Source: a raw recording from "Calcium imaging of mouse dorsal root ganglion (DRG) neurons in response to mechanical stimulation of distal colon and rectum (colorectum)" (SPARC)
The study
The authors remove mouse colorectum with its spinal nerves and dorsal root ganglia (DRGs) still attached, stimulate the colorectum mechanically and then chemically, and image neurons in ganglia from T12 to S1 to find which respond and where they lie.

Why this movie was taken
It is one of many recordings in that survey, not chosen for what it shows. It films the T13 DRG of a male mouse, 25.8 weeks, zymosan group (not explained in the record). VGLUT2 sensory neurons express GCaMP6f (brighter when calcium rises); few neurons in a ganglion serve the colon. By its file name, the stimulus is mucosal shear, fluid flow along the colorectal lining (20-30 ml/min in the record); onset times are not recorded. Live widefield imaging; 175 frames, 0 to 34.8 s, one kept in 12 of 2100, so brief events can be missed. Scale not recorded; the record's pixel size and frame rate do not fit this file. Top: fluorescence as deposited, reduced in size. Bottom: same field aligned, each spot's rise over baseline relative to its surroundings (black none, white 8%), lightly smoothed; it hides field-wide changes, and focus shifts, movement or drifting debris can light it up. Rings or crescents there when tissue shifts are probably dust.

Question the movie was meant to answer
Do any neurons in this ganglion change their calcium signal during mucosal shear, and if so which, where and when?

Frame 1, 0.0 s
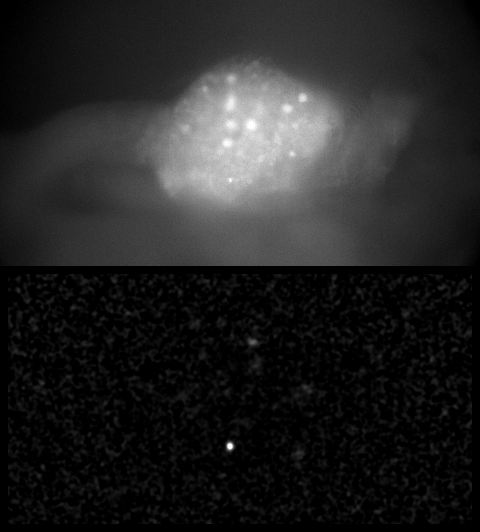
The T13 dorsal root ganglion holds the cell bodies of sensory neurons, each sending one axon branch to the periphery and another to the spinal cord. From other work, colonic afferents at this level travel mainly in the lumbar splanchnic nerves. Flow along the mucosa should deform their endings and open mechanically gated channels; spikes then run to the ganglion, where those invading the soma open voltage-gated calcium channels and brighten GCaMP6f. Most T13 neurons serve other tissues, so few, if any, should answer shear.

The ganglion sits as a bright mound between its dimmer nerve and root attachments. About a dozen round somata stand out over a hazy glow from out-of-focus neurons, but their brightness alone reflects indicator level, resting calcium and depth, not firing. Nearly all are dark in the rise map, so they are near baseline.

The exception is one small, compact spot near the ganglion's lower margin, which is already well above baseline and coincides with a bright point in the raw image. It may be a small neuron with raised calcium, either spontaneously active or already driven, since shear onset is unknown. It is smaller than the other bright somata, so a drifting particle remains possible; its later time course should help decide. A few faint patches elsewhere are too weak to call responses.

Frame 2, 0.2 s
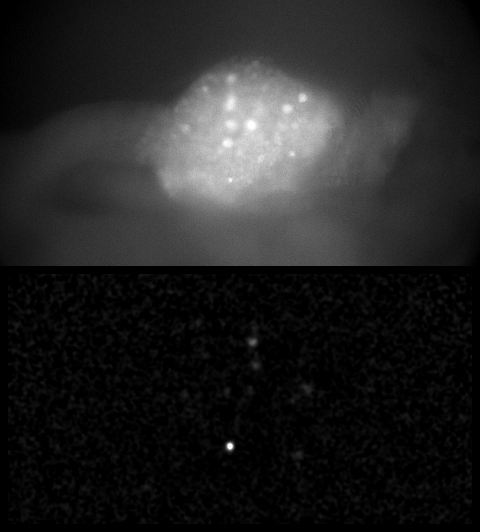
The ganglion's activity barely changes over this fifth of a second. The small spot near the lower margin stays high, without moving or spreading. That steadiness fits a neuron holding raised calcium: in other work, GCaMP6f takes hundreds of milliseconds to fade after a burst, so a level signal this briefly cannot separate ongoing firing from slow decay. A lodged particle would look equally steady, although one drifting quickly is now less likely.

The faint patches recur in the same places, including two near the ganglion's upper margin, so they are probably not just random noise. They avoid the brightest somata and may come from dim or deeper neurons with slightly raised calcium, but slow bleaching or a small focus change could also leave early frames marginally above baseline. The apparent strengthening of the upper pair is too small to count as a response. No neuron clearly switches on here, and nothing yet marks the start of shear.

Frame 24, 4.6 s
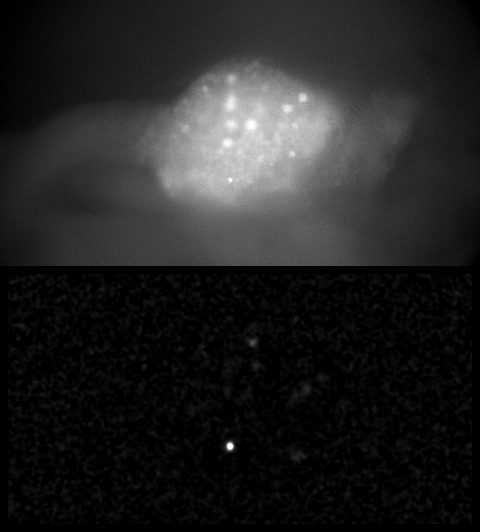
The candidate neuron near the lower margin is still gaining calcium in this interval, while no other neuron clearly switches on. Its raw brightness climbs by about 4% from 0 to 3.6 s and stays near that peak to 4.6 s; the rise map tops out at 8% and hides this. In DRG somata GCaMP6f usually returns to baseline within 1-2 s of a spike (PMC6513768), so if the spot is a soma, repeated spiking or slow calcium clearance probably sustains it. A slow gain in place is less expected of a lodged particle, although its very small size still allows one. A signal already high in the first frame cannot be tied to shear.

The upper pair of faint patches weakens slightly, while the right-hand one strengthens a little and spreads, so they share no rise and decay. Slow bleaching, a small focus change or weak resting activity explains this better than a common response to flow. The large bright somata remain near baseline, so there is still no sign of recruitment by shear.

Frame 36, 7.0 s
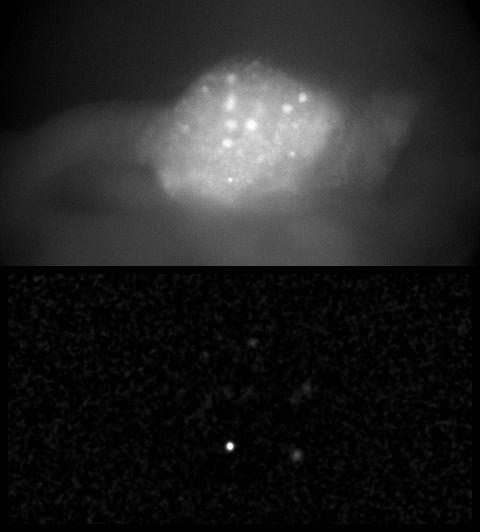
One dim, probably deep neuron near the ganglion's lower right margin has begun to raise its calcium. A faint patch there climbs fastest between about 4.6 and 5.2 s and then more slowly to about 6.8 s, gaining some 3% in all, while the upper pair fades. Bleaching shared across the ganglion would not lift one place alone. The patch is broader and softer than the small bright spot, and no distinct soma stands out there in the raw image, as expected if light from a cell below the focal plane is scattered. A few spikes would produce so small a rise. It lies near the ganglion's sloping edge, where a slight focus shift could mimic it, but its rise starts before the only detectable movement of the ganglion, a tiny one near 5.6 s. Without an onset time it cannot be assigned to shear.

The lower-margin candidate stays fixed and bright but passes its peak, losing about 2% of its raw brightness above the map's ceiling, so if it is a neuron its firing may already be easing. The large bright somata show no sustained rise.

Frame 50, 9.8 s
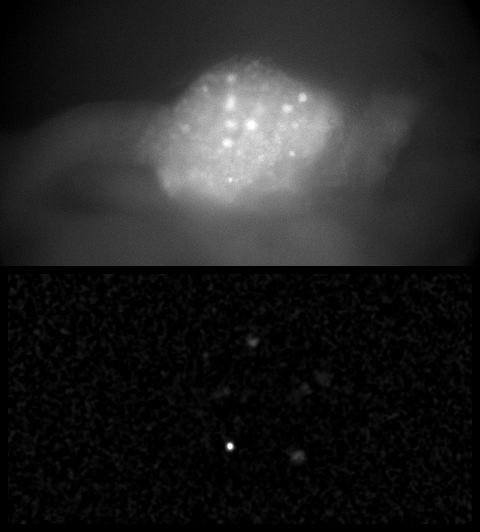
No neuron clearly switches on over these 2.8 s, so recruitment by shear is still not evident. The dim lower-right candidate keeps its small signal and broadens slightly by 9.8 s without getting stronger. This fits sustained weak activity in a deep cell better than one brief burst, which should have faded by now, although a slow focus change at the sloping edge would also persist.

One upper-margin patch is now slightly stronger than at 7.0 s, so its earlier fading was not a lasting decline and bleaching alone cannot explain it. A fainter patch toward the ganglion's right side comes and goes and is only marginally clearer at the end. These sites do not rise together, as a shared volley might make them.

The small lower-margin spot stays fixed and above the map's ceiling, but its raw brightness slips by another 1-2%. If it is a neuron, calcium entry is falling slowly behind clearance, as when firing eases rather than stops, and nothing in this drift marks shear onset.

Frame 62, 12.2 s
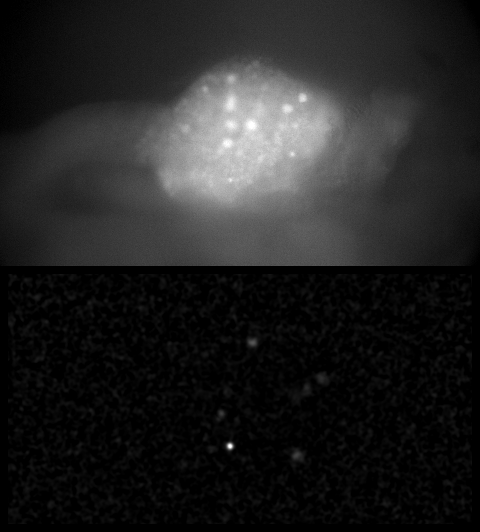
A second small site starts to raise its calcium at about 11.4 s, while the lower-margin candidate's decline steepens. The new site lies a short way above that spot, beside the lowest large bright soma in the central column, where the raw image already shows a dim lobe that is probably an adjoining cell. It gains nearly 3% by 11.8 s and holds that to 12.2 s. A cell beginning to fire would brighten this quickly, but so far the rise is small and brief. The bright soma itself neither moves nor changes brightness, so a tissue shift is a poor explanation; the signal needs to persist or grow to count as a response.

The lower-margin spot loses about 4% of its raw brightness, mostly after 10.4 s. It stays in place and no wider as it dims, whereas a particle going out of focus would spread. If it is a neuron, its spiking is probably slackening as calcium is cleared.

The upper-margin, right-side and lower-right patches persist weakly without rising together, so no shared response marks shear.

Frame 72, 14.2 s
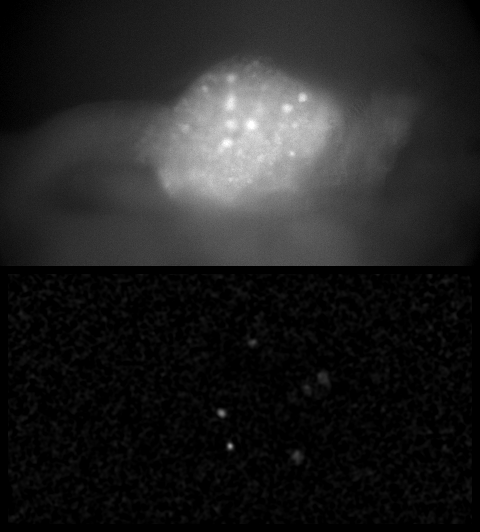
One neuron in the lower central ganglion raises its calcium in two steps as the lower-margin candidate declines. The site beside the lowest large bright soma slips back from nearly 3% to 1-2% above rest at 12.6-13.2 s, then climbs steeply to about 7% by 14.2 s, forming a compact, soma-like spot. A small first rise that only partly decays, followed by a larger one, fits a few early spikes and then repeated firing whose calcium accumulates. A tissue shift is unlikely, because the bright soma beside it and the other somata keep their place and brightness.

The lower-margin spot fades progressively in place, losing about half of what it still had at 12.2 s. It dims without widening, which favours a cell whose firing has slowed and whose calcium is being cleared over a particle leaving focus, though its small size leaves its identity open.

These opposite changes argue against a common focus shift. The other patches stay weak, and without an onset time neither change can be assigned to shear.

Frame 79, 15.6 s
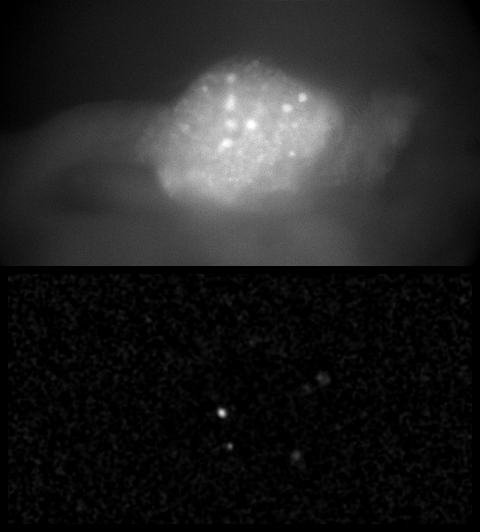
The neuron beside the lowest large bright soma is now the best candidate for activation in this ganglion. Its calcium signal climbs until about 15 s, then levels off at 10-11% above its earlier raw brightness through 15.6 s, staying compact and fixed. A steep rise lasting nearly two seconds from 13.2 s, then a hold, suggests repeated spikes whose calcium entry is coming into balance with clearance; one spike would peak and start fading well before this. The bright soma's centre and far flank stay unchanged while the lobe brightens, so neither a passing particle nor local movement explains it well.

The lower-margin candidate keeps fading in place, to less than half the map's range. In DRG somata GCaMP6f usually returns to baseline within 1-2 s of a spike (PMC6513768), so if the spot is a neuron, slowing spikes or gradual calcium clearance probably sets this slower pace.

The upper-margin patch also fades, losing about a third of its small signal in this interval and most of it since 12 s, while the right-side and lower-right ones stay weak. One neuron switching on does not make a population response, and without an onset time it cannot be tied to shear.

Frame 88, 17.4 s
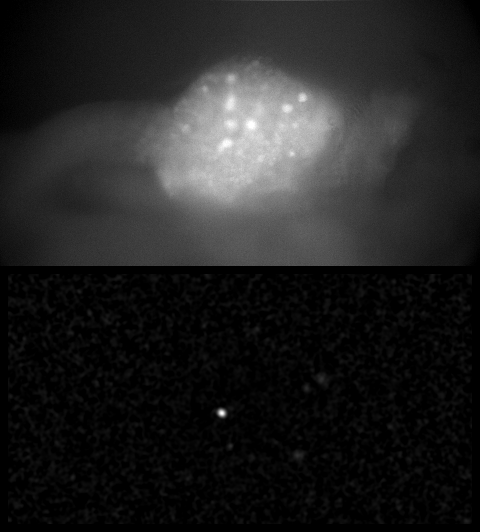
The neuron beside the lowest large bright soma is still raising its calcium, so the levelling-off at 15.6 s was not its final plateau. Its raw brightness creeps from about 10.5% to 12.4% above rest over the next 1.8 s, and the centre of its spot reaches the map's 8% ceiling. A steep entry followed by slow gain over about four seconds fits continued spiking, with calcium delivered slightly faster than pumps and buffers remove it. It stays compact and fixed, and in the raw image it is a lobe on the bright soma's flank, probably an adjoining cell, while that soma itself does not change.

The lower-margin candidate fades almost to baseline without shifting or widening. Its steep decline, spread over about seven seconds since 10.4 s, resembles a neuron whose firing tapers off more than a particle slowly leaving focus.

The upper-margin patch loses the last of its signal, and the right-side and lower-right patches stay weak; no other soma joins in. Activity remains confined to isolated sites, with no link to shear established.

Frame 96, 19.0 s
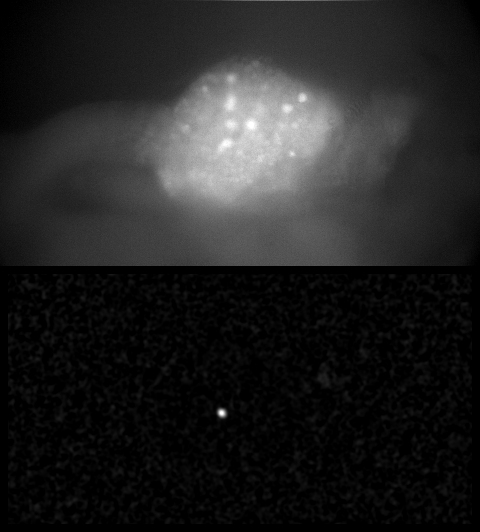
The neuron beside the lowest large bright soma gains slightly more calcium over these 1.6 s, to about 13.5% above its earlier brightness, more than seven seconds after its first rise. GCaMP6f would have faded visibly by now after one short burst, so continued spiking, or slow calcium clearance after an intense discharge, probably sustains it. Its compact signal stays fixed, with its centre at or near the map's ceiling, where such a gain is hidden.

The lower-margin candidate sinks into the background of the rise map by about 18.4 s, with only about 1% of excess left in the raw image. If it is a neuron, it is nearly back at rest. The lower-right patch fades too, mostly between about 17.4 and 18.6 s; this fits a deep cell falling quiet, and no movement of the ganglion accompanies it, although a small focus change at that sloping edge is not excluded. Only a diffuse right-side patch remains, and no other soma joins in. One sustained active cell, without an onset time, still does not show a response to shear.

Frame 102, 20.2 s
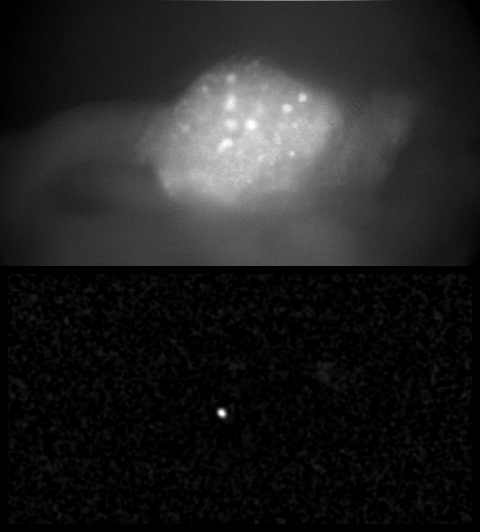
The neuron beside the lowest large bright soma approaches a plateau: its raw brightness gains only a few tenths of a percent over these 1.2 s, to nearly 14% above its earlier level. The slightly wider saturated core at 20.2 s fits that small gain and does not suggest calcium spreading to a neighbouring cell. Almost nine seconds after its first rise there is no sign of decay, which favours continuing spikes over the tail of a single burst. In DRG neurons loaded by long spike trains, calcium can pause on a plateau as it falls, and mitochondrial uptake helps set recovery after large loads (PMC6709205), so slow handling could also prolong the signal, but probably not keep raising it.

The lower-margin candidate and the lower-right patch stay near baseline, so neither resumes activity. The right-side patch remains weak and diffuse, and no other soma joins in. This looks like one cell's sustained discharge, still without a link to shear.

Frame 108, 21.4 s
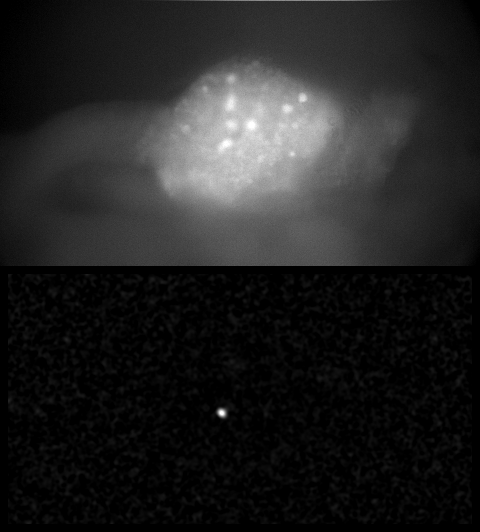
The neuron beside the lowest large bright soma keeps its calcium high, about ten seconds after its first rise, while the rest of the ganglion becomes quieter. Its signal stays compact and fixed, and its raw brightness holds level at nearly 14% above rest, so the slow gain has ended. Calcium entry from ongoing spikes is probably now close to balance with clearance.

The diffuse right-side patch weakens mostly between 20.4 and 20.8 s and is almost gone by 21.4 s. Weakly active deep cells falling quiet could do this; the bright somata show no change in sharpness or position, but a slight change on the ganglion's slope could still be too small to see in them. The active neuron's signal holds through that change, which makes a focus artefact less likely there. No other soma joins in, and nothing links its discharge to shear.

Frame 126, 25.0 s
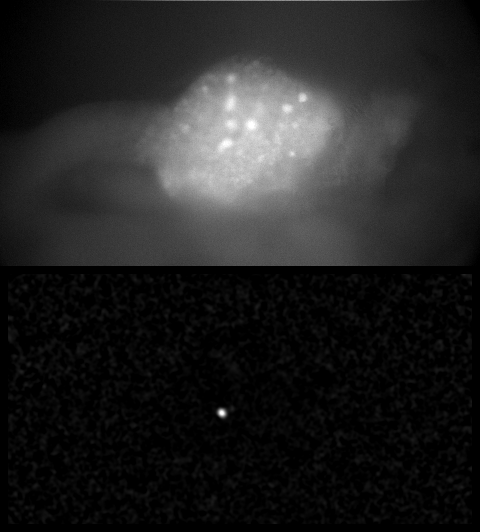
The neuron beside the lowest large bright soma keeps its calcium high for another 3.6 s, more than thirteen seconds after its first rise. Its raw brightness stays within about 1% of its plateau, so no long pause in firing is hidden above the map's ceiling, and the matching lobe on the bright soma's flank persists. Continued spiking with little adaptation is the likeliest cause, with slow calcium clearance perhaps helping. A lasting displacement of the bright soma is unlikely, because that would dim its opposite flank, which keeps its brightness.

A faint patch near the upper central somata appears around 22.0 to 23.2 s, overlapping a weaker return on the right side, and both nearly vanish by 25.0 s. Their weakness and overlap suggest a slight focus change more than neurons firing. No other soma joins in, and shear timing remains unknown.

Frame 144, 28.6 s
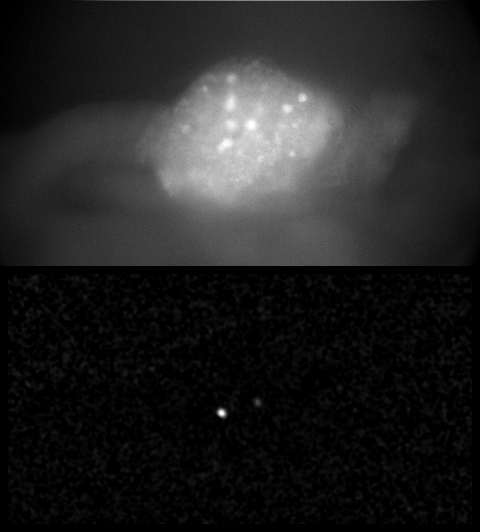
A second neuron, in the central ganglion just beyond the brightest soma, probably raises its calcium. Its raw signal starts up at about 26.4 s, pauses near 1.3% to 27.2 s, climbs to just over 3% at 28.0 s and slips to 2.7% by 28.6 s. A two-step rise over about a second and a half suggests several spikes in succession, since one would peak faster. The spot is compact and fixed, but no distinct soma stands out there in the raw image, so it is probably a dim or deeper cell. The neighbouring bright soma shows no matching change, which makes a shift less likely, though debris is not excluded.

The neuron beside the lowest large bright soma holds its plateau, about seventeen seconds after its first rise, so continued firing remains likely. The second site starts some fifteen seconds later, so the two do not look like one synchronous volley, and neither can be tied to shear.

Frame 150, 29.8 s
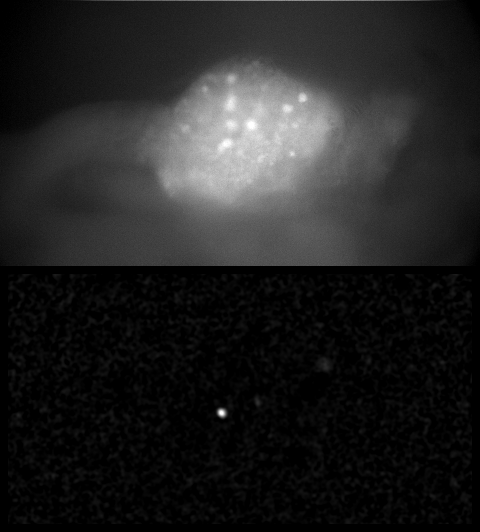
The second neuron, just beyond the brightest soma, is clearing its calcium, but its signal has not ended. It falls from 2.6% above rest at 28.8 s to about 1.4% at 29.2 s, then holds near 1.6% to 29.8 s, roughly half its peak, with a slightly elongated trace. The first fall is as fast as GCaMP6f allows once spikes stop, and the pause suggests a few further spikes or slower clearance. A transient tissue shift beside the bright soma is less likely, since the soma keeps its place and brightness.

The neuron beside the lowest large bright soma stays on its plateau, now more than eighteen seconds after its first rise. The two sites therefore behave differently: one brief and weak, the other sustained.

A diffuse patch appears from about 29.4 s near the upper right margin, beyond the bright soma there. It is broad, faint and on the ganglion's slope, so a small focus change is at least as likely as a deep cell becoming active. Nothing links these signals to shear.

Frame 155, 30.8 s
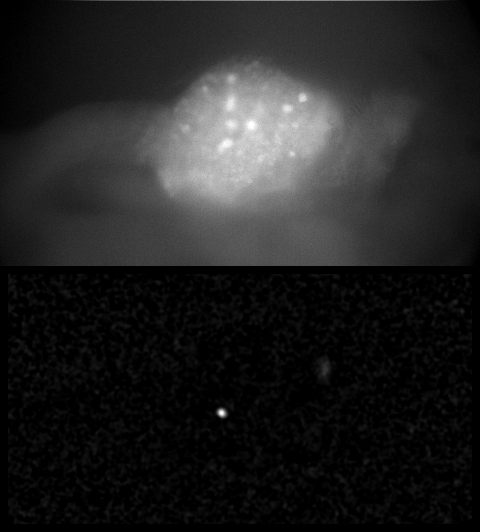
The second neuron, just beyond the brightest soma, goes on losing calcium slowly: from about half its peak at 29.8 s its signal falls to 1% above rest by 30.2 s and to about 0.6% by 30.8 s, nearly lost in the noise but not quite gone. If it comes from a cell, the transient has now lasted more than four seconds. GCaMP6f usually returns to baseline within 1-2 s in colorectal DRG somata (PMC6513768), so several spread-out spikes fit better than one.

The neuron beside the lowest large bright soma still holds its calcium high, some nineteen seconds after its first rise. Its spot is fixed and its raw brightness is within about 1% of its plateau, so there is no clear sign that its discharge, or the slow clearance that could mimic one, is ending.

The patch near the upper right margin persists but stretches and shifts slightly down the ganglion's slope by 30.8 s. A soma would brighten in place, so this weakens the deep-cell reading and favours a focus change, tissue movement or drifting debris. No other soma joins in, and shear remains untimed.

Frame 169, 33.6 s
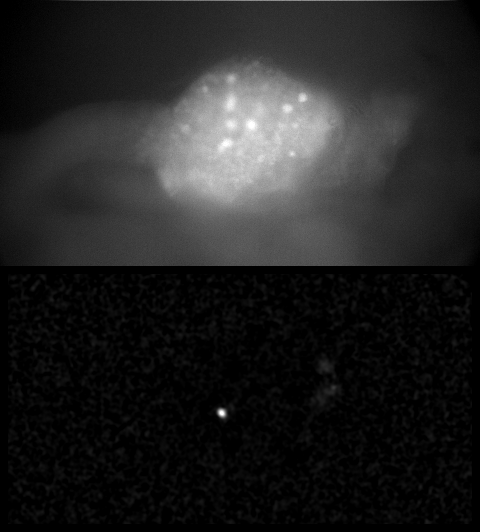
The neuron beside the lowest large bright soma still holds its calcium high, about twenty-two seconds after its first rise. Its spot stays fixed and its raw brightness remains 12-13% above rest, so there is no clear sign of clearance overtaking entry. Sustained spiking remains the likeliest cause; displacement is unlikely because the bright soma beside it keeps its brightness.

The second neuron, beyond the brightest soma, returns to baseline by about 31.6-31.8 s and stays quiet, completing one small calcium transient of about five seconds.

Near the upper right margin, the faint patch stays in place and becomes rounder by 32.6 s, so the downslope shift noted at 30.8 s did not continue. A second, oblique patch then appears just below it, faint at 33.2 s and clearer at 33.6 s. Two deep neurons activated in turn could do this, but the new patch is elongated, and a small ring-like mark lies beside it in the raw image. Dust or debris, exposed by tissue movement or a focus change on this slope, is therefore more likely than spiking. No other soma joins in, so recruitment by shear remains unproven.

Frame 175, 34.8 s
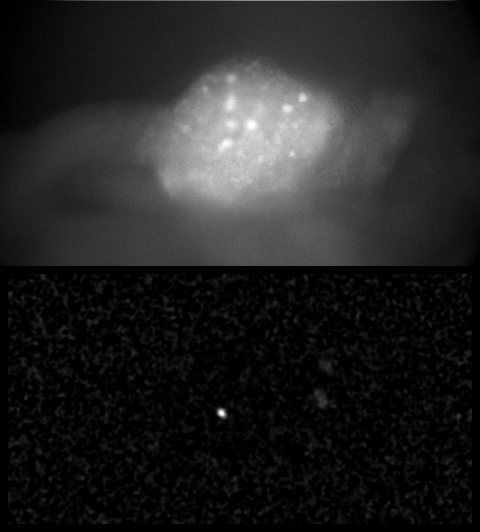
The neuron beside the lowest large bright soma still holds its calcium high when the recording ends, more than 23 s after its first rise. Its return to rest is never seen, so sustained spiking cannot be told from slow calcium clearance. Colonic mucosal afferents typically answer stroking with a brief burst and are rare in the splanchnic supply (PMC6288476), so so long a discharge is not what a typical one would give.

The two patches on the ganglion's upper right slope now look less like neurons. They join into a crescent around a dark centre by about 34.2-34.4 s, then separate and weaken, and the small ring-like mark beside them remains faintly visible in the raw image. Dust, with the tissue shifting beneath it or going slightly out of focus, explains this better than two somata firing in turn.

Overall, one neuron shows a sustained calcium rise from about 11.4 s, and a second probably a brief one from 26.4 to 31.6 s; the early lower-margin signal and a weak lower-right one remain ambiguous. Most visible somata show no clear rise, as expected if few T13 neurons serve the colon, but without a shear onset none can be called shear-responsive.

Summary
T13 sensory neurons carry signals from peripheral tissues to the spinal cord. From other work, flow that deforms colonic endings should trigger spikes; those reaching the soma admit calcium, which GCaMP6f reports. In this movie most visible somata stay near baseline, and activity is confined to a few separate sites.

A small spot at the ganglion's lower margin is already high at 0 s, gains about 4% to a peak near 3.6 s, eases from about 5 s and falls steeply from 10.4 s, reaching background in the rise map by about 18.4 s. It fades in place without widening, which fits a cell falling quiet better than a particle leaving focus, but it is only about half the width of the bright somata. A neuron beside the lowest large bright soma first raises its calcium at about 11.4 s, climbs steeply from 13.2 s to about 10% at 15 s, peaks near 14% at 20 s and stays within about 1-2% of that to 34.8 s. Continued spiking or slow clearance could sustain it. A second, dimmer cell probably shows a transient of about 3% from 26.4 to 31.6 s. A broad lower-right patch rises by about 3% from 4.6 s and fades mostly after 16 s; it may be a deep cell. The other weak patches on the slopes are more likely focus changes or dust.

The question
The movie answers this partly. One neuron, in the lower central ganglion beside the lowest large bright soma, changes its calcium signal: it is absent at 9.8 s, rises from about 11.4 s, and is high at 19.0, 28.6 and 34.8 s, when the raw image also shows a bright lobe on that soma's flank. The soma itself keeps its brightness, so displacement does not explain it. A second, just beyond the brightest soma, probably responds briefly, peaking near 28.0 s and still visible at 28.6 s. The lower-margin spot, present at 0.0 and 9.8 s but gone by 19.0 s, may not be a cell body. Because shear onset is not recorded, the movie cannot show whether any change occurs because of shear.

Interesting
1. The central neuron shows almost no decay for more than 14 s after its peak. This could mean slowly adapting firing or slow calcium clearance. Colonic mucosal afferents usually fire brief bursts and make up only about 4% of mechanosensitive splanchnic afferents (PMC6288476), so it may instead be another afferent type or spontaneously active. I am confident of the rise but not of its cause. Repeated timed shear, no-flow controls and soma recording would separate these.

2. The lower-margin spot's fall steepens about a second before the central neuron first rises. If both are neurons, one stimulus might silence one ending while exciting another, or the overlap may be chance. Confidence is low, since the spot is very small and was already easing. Focal stacks would identify it; repeated trials with no-flow controls would test the pairing.

3. The second neuron gives a brief, weak rise while the first stays high. In a recording of the same field labelled as probable distension, its place brightens several times by 3-6%, and the lower-right patch steps up by about 5%. Both are therefore more likely cells than chance artefacts, and they may be stretch-sensitive or spontaneously active rather than tuned to shear. Confidence is moderate that they are cells and low for their tuning; small tissue shifts also occur in that recording. Full-rate analysis with timed stimuli and retrograde labelling from the colorectum would test this.

